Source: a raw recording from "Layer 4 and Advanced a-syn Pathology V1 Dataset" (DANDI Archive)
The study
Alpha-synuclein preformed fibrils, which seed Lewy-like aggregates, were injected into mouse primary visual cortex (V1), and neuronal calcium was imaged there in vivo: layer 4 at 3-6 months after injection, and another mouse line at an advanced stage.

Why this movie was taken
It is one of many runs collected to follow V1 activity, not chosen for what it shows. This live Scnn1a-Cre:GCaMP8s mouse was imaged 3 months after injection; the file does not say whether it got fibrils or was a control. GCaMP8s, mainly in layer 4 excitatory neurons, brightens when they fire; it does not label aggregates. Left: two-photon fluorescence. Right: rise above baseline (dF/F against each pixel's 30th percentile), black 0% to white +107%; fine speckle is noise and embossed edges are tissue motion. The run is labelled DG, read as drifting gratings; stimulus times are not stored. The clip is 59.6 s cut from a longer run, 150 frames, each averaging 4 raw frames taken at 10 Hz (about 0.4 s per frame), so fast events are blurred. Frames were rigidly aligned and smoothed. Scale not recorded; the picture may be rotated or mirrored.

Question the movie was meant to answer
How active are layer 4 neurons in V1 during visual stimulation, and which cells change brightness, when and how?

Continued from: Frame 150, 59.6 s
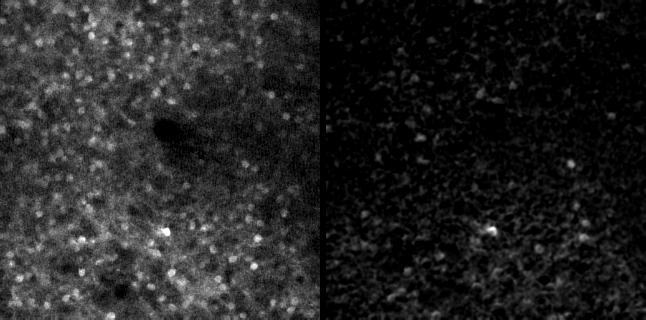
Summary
Layer 4 excitatory neurons receive thalamic visual input, excite one another and are held sparse by inhibition. GCaMP8s reports their recent firing as a calcium rise. Across the minute, a few scattered neurons led at any time (for example 0.0, 14.8 and 30.8 s), and the active set turned over within seconds.

Brief rises of diffuse signal crested near 10.0, 14.0, 18.0-18.4, 26.0, 30.0, 38.0, 49.6-50.0, 54.0 and 57.6-58.0 s, with weak or regional ones at 34.0, 42.0 and 46.0 s. These times sit on a 4 s grid. They probably reflect shared drive to dendrites and axons, with tissue motion and focus contributing. In the deepest lulls, near 28.0, 44.0 and 56.0 s, the whole field fell 11-18% below its usual level, so neuropil probably went quiet too. Some neurons began before a rise or outlasted it, so each cell also followed its own input.

Most episodes lasted from under a second to several seconds. One neuron stayed high from 0.0 s to about 17 s. The clip ended with a soma between the gaps, the leader from 42.0 s, responding strongly again at 59.6 s.

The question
This movie answers it partly. It shows which cells brighten and when: among 171 somata that were clearly active at least once, a median of 11 (range 2-29) stood out in any frame. Rises occur within one or two frames, and decays range from under a second to many seconds. The frames at 0.0, 14.8, 30.8, 49.2 and 59.6 s show the changing sets; 17.2, 32.0 and 48.0 s show abrupt onsets.

Part of the activity is probably visual. The field signal and the onsets of somatic responses both follow a 4.0 s cycle; the same field rhythm appears in three other grating runs, one from this mouse, and in neither of two spontaneous runs examined. Without stimulus times, orientation tuning still cannot be measured, and no single cell's response can be called visual. Averaging hides fast events, and motion makes weak rises doubtful. It says nothing about pathology, because treatment is unknown.

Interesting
1. The broad rises look stimulus-locked. In ten of fifteen 4 s cycles the field in mid-cycle was 7-19% above its level at the cycle's ends. About a quarter of active somata had their strongest rhythm near 4 s, against about one in twenty in this mouse's spontaneous run. A repeating grating is the likeliest cause, and neuropil in layer 2/3 is known to respond to gratings more reliably than nearby somata (PMC5519560). My confidence is fairly high for the rhythm and moderate for the cause: the rise around 36.4 s does not fit, and cycles near 2, 6, 22 and 34 s were weak or absent. Test it with stimulus logs, and pupil, running and motion records.

2. Some neurons return in different company. Somata in matching positions are active at 0.0 and 30.8 s, 14.8 and 49.2 s, and 42.0 and 59.6 s. They may share tuning with different partners, or be intrinsically excitable. Recurrence is fairly sure; its cause is not. Test it by tracking cells over repeated gratings and darkness.

3. Some episodes far outlast GCaMP8s decay, whose median half-time after gratings in V1 is about 0.14 s (PMC10060165): from 0.0 s for about 17 s, and from 31.6 s for about 9 s. Equally long ones occur in this mouse's spontaneous run, so gratings are not needed. Repeated firing is likely, while slow calcium clearance is possible. Test it with targeted electrophysiology, then compare fibril-injected and control mice.

